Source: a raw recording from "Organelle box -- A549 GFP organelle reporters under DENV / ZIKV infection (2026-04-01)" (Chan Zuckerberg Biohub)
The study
Live human A549 lung adenocarcinoma cells, each well carrying one GFP-tagged organelle marker (SEC61B, TOMM20, EEA1 or CLTA), were imaged in 3D every 6 hours in uninfected, Dengue-virus-infected and Zika-virus-infected wells, two wells per condition. The collection allows organelles and cell shape to be compared across conditions over time.

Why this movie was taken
It is one of 17 EEA1 fields from the Dengue wells, here well C3; nobody chose it for what it shows. Left: GFP-tagged EEA1, marking early endosomes, as a maximum projection that may not span the cells' whole depth, shown with gamma 0.7 and fixed contrast; the brightest parts can saturate. Right: label-free phase of the same field, one plane. There are 4 frames, at 0, 6, 12 and 18 h after the first; filming began a few hours after virus was added, exact delay and dose not given. Scale 0.352 µm per pixel as stated. No channel reports which cells are infected. Cells can move, divide or detach unseen between frames, and bleaching, drift and focus are uncorrected.

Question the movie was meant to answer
In a Dengue-virus-treated well, do the number, brightness or distribution of EEA1 spots, or the shape and number of cells, change over 18 h, and if so how?

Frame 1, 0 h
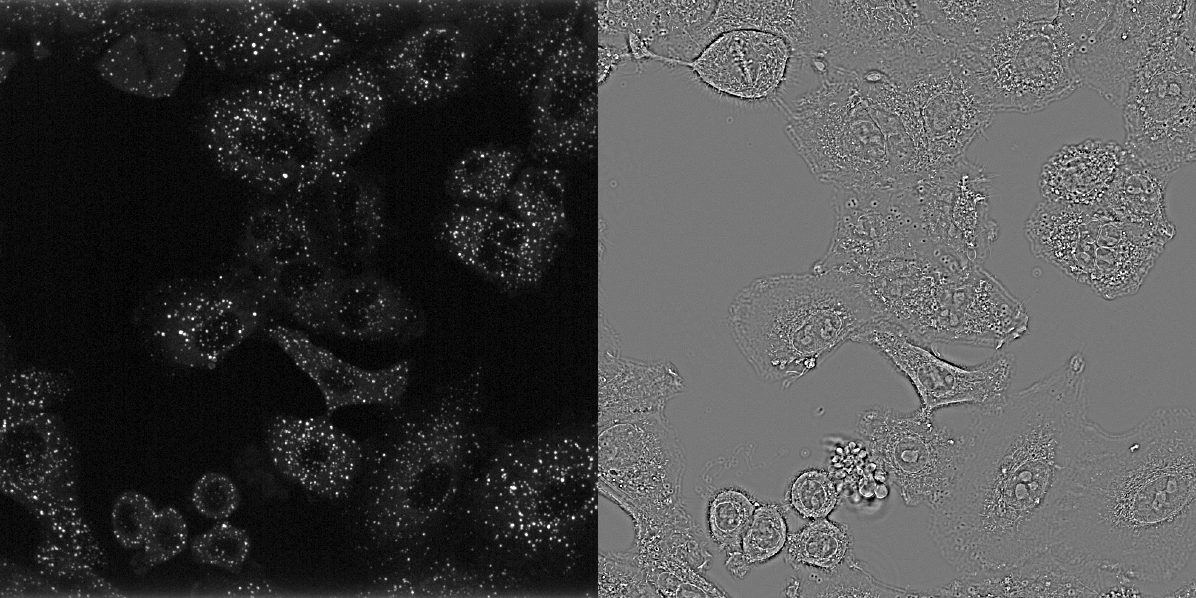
These A549 lung epithelial cells are sorting endocytic cargo through early endosomes, each visible as a spot of EEA1-GFP. EEA1 is a long tether that binds Rab5 and the lipid PI3P on these membranes, capturing incoming vesicles for fusion before cargo is recycled or sent toward lysosomes. In other cells, dengue virus enters by clathrin-mediated endocytosis, passes through Rab5-positive early endosomes and fuses mainly after they mature into late endosomes [PMC2592694]; it then replicates on ER membranes. The experiment asks whether virus exposure alters this compartment or the cells' shape and survival; some entry has probably already occurred.

Most cells are flat and spread in loose islands, with many separate endosomes throughout the cytoplasm and few over the nucleus. Endosome brightness varies between neighbours: the cell beside the open gap and one at the lower right carry particularly bright ones, perhaps from differences in expression or fusion. At the upper left, a rounded cell with retraction fibres and a central chromosome plate is in mitosis; its EEA1 is mostly diffuse, with a scatter of spots left. Losing PI3P releases EEA1 from endosomes in interphase cells [PMC8946653], so a fall in PI3P is one possible cause, but nothing here reports the lipid. Four small rounded cells keep punctate EEA1 around their nuclei, beside a blebbed, nearly EEA1-negative body that is probably an apoptotic corpse. Death this early cannot be assigned to virus, since infection is unmarked.

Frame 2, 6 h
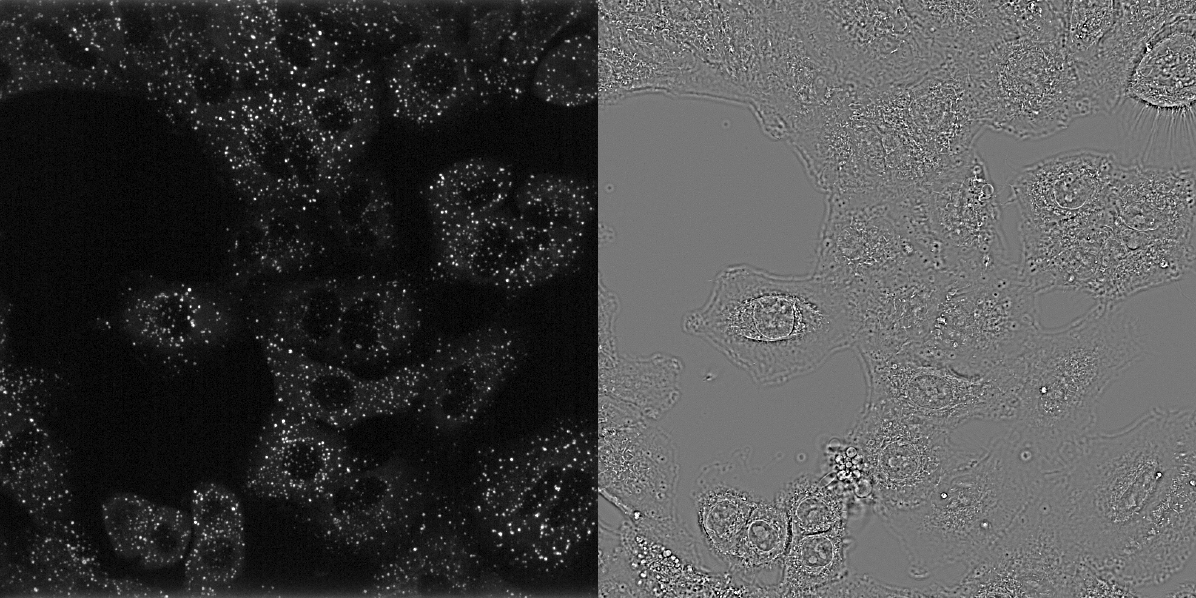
These cells keep spreading, moving and probably dividing, and their early endosomes keep pace with the growing cell area. Cells now cover about 80% of the field, up from about 71%, while resolvable EEA1 spots rise by about a fifth and stay equally bright. The compact island on the right has flattened and widened slightly, yet its endosomes are about as dense as before, near 9 per 100 µm²; flattening may also separate spots that overlapped in the thicker cells. The spindle-shaped cell has broadened against its neighbours, keeping scattered EEA1 spots. The mitotic cell at the upper left is gone and spread cells occupy the area, so it probably divided and flattened, though its daughters cannot be traced. Another rounded cell with retraction fibres at the upper right, cut by the field edge, is probably in mitosis; its EEA1 is largely diffuse but many spots remain.

The four small cells have enlarged and sit as two close pairs, suggesting spreading daughters of recent divisions; the corpse beside them persists. By contrast, the cell at the left gap holds its endosomes somewhat closer to an intact nucleus under a thicker centre, leaving its thin margin nearly empty, perhaps through dynein-driven transport or early rounding. Its spot number is little changed, and one such cell is not evidence of a dengue effect.

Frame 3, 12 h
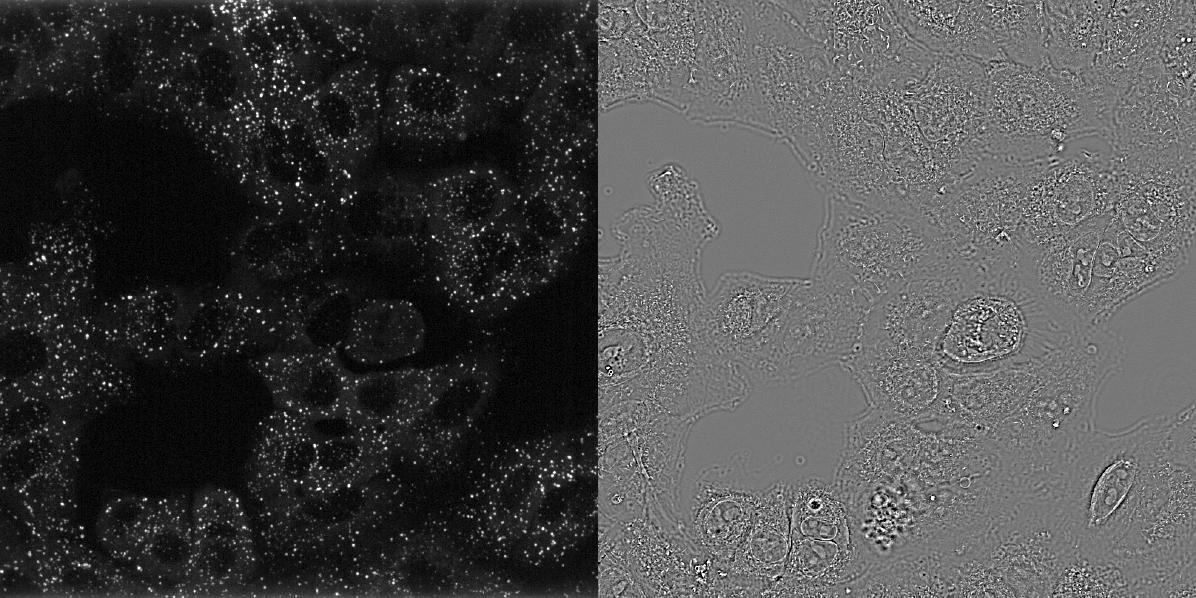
These cells are closing the open space while still dividing, and their early endosomes remain numerous and separate. The sheet on the left has advanced and met the cell at the left gap, splitting the gap in two; EEA1 spots fill the new cell area, including a lobe with a ruffled tip. That cell's position now holds two adjacent nuclei, each with scattered endosomes, so it may have divided, although a neighbour could have moved in. Either way, tight perinuclear gathering did not persist there; it may have been an early step toward rounding.

In the central island another cell has rounded up around a chromosome plate, and its EEA1 is mostly diffuse, with sparse spots near its edge, as in the mitosis at 0 h. The upper-right mitotic cell has been replaced by spread cells, so it probably completed division. At the top edge, cells have become crowded with bright EEA1 spots, which could reflect more endosomes, higher expression or a thicker cell. The four small cells keep flattening, one now with a round vacuole-like body. The corpse remains a single beaded cluster, but lies about 20 µm from its earlier place and against newly spread cells, so it is probably loosely held or being carried by them. No widespread death or endosome loss appears, but without an infection marker this cannot show whether dengue is replicating.

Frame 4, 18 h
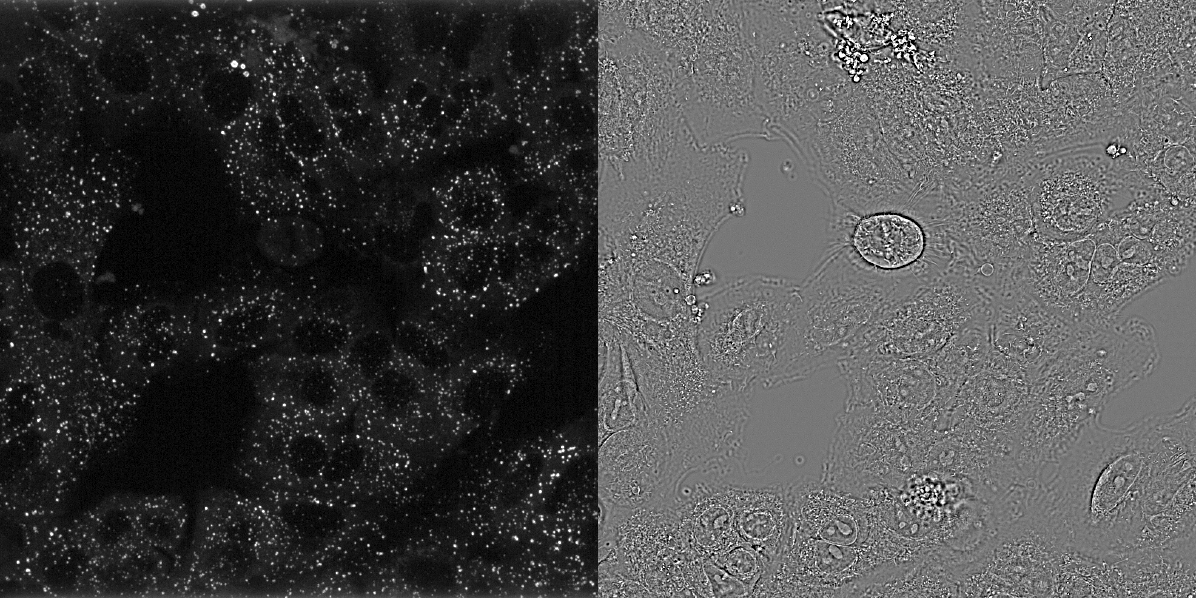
These cells are still spreading and dividing at 18 h, and most keep numerous, separate early endosomes. The left sheet has advanced into the upper gap, its ruffled lobe replaced by a broad, endosome-filled front. A dim cell bordering this gap has rounded up around a chromosome plate, held by retraction fibres, with EEA1 mostly diffuse and only a few spots left. The earlier central mitotic cell is gone; spread cells with punctate EEA1 fill its place, consistent with completed division and return of the tether to endosomes.

At the top, a blebbed, refractile cluster has appeared where strongly punctate cells lay. Most bright EEA1 spots there are gone, replaced by diffuse haze with a few large bright bodies nearby, so at least one cell has probably died, though drifting debris is possible. The older corpse persists and has shifted again, now overlying a spread cell.

The endosomes themselves have not dimmed: typical EEA1 spot brightness matches that at 0 h, and spots per covered area are equal or slightly higher, even though cells now cover about 94% of the field. The extra spots therefore come mostly from more spread cell area. This field shows no general endosome collapse or widespread death; attributing subtler changes to dengue needs uninfected wells and an infection marker.

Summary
Early endosomes receive internalised cargo and sort it for recycling or degradation. EEA1 is recruited by Rab5 and PI3P and tethers incoming vesicles to them for fusion. In other work, dengue virus passes through this compartment, fuses mainly in late endosomes [PMC2592694] and replicates at the ER.

At 0 h, spread cells in loose islands held many separate EEA1 endosomes outside their nuclei, alongside one mitotic cell, four small rounded cells and a probable corpse. By 6 h the right-hand island had flattened, the small cells were spreading, and another cell was probably in mitosis. By 12 h the left sheet had met the cell in the gap, where two nuclei now lay, a central cell had rounded for division, and cells at the top edge had grown bright with EEA1 spots. By 18 h the gaps were smaller and another cell was in mitosis, but a blebbed cluster had replaced those bright cells, suggesting a new death. Endosomes stayed punctate and equally bright in interphase cells throughout.

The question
The movie answers this partly. Resolvable EEA1 spots rise by about 45% over 18 h (roughly 1,630 to 2,360), while covered area grows from about 71% to 94% of the field; spots per covered area rise only about 10%, and typical spot brightness does not change. There is no general clustering or loss. The slight perinuclear gathering in one cell at 6 h did not persist. Cells flatten, spread and appear more numerous, through probable divisions and perhaps immigration. The clearest possible death during filming is the cluster at 18 h.

Measured the same way, spots per covered area rose about 30% in two uninfected fields (one per well), but changed by only about -10% to +2% in three other dengue fields. Spot brightness stayed nearly level in all of these. That is a lead, not a dengue effect: two wells per condition, different cell densities and no infection marker cannot separate virus from well or crowding.

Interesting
1. Four cells in or probably in mitosis, one per frame, show largely diffuse EEA1: only about 20–27% of their signal stands above the diffuse level, against about half in sampled interphase cells. Spots persist, and a rounded cell in an uninfected well looks similar, so dengue need not be the cause. Loss of PI3P is a guess, and rounding also raises the diffuse level in projection. Minutes-scale 3D imaging with PI3P and chromosome reporters would test this.

2. The lower-right region keeps bright endosomes from 0 to 18 h, typically about 1.4 times the field's median, while some central cells remain dim. Endosome state, or EEA1-GFP expression, may persist within cells; overexpression can itself enlarge endosomes. The difference is measured, but its cause and exact cell identities are not. Tracked cells could be stained for total EEA1 and tested for cargo uptake and viral RNA.

3. A probable apoptotic corpse, nearly EEA1-negative, seems to persist for 18 h as one beaded cluster. It shifts by about 20 µm between 6 and 12 h and again by 18 h, ending over a spread cell. Neighbours may carry it or be clearing it slowly, or it may merely stick to them. Persistence is likely, engulfment speculative. Frequent imaging with membrane and pH-sensitive corpse labels would distinguish these.

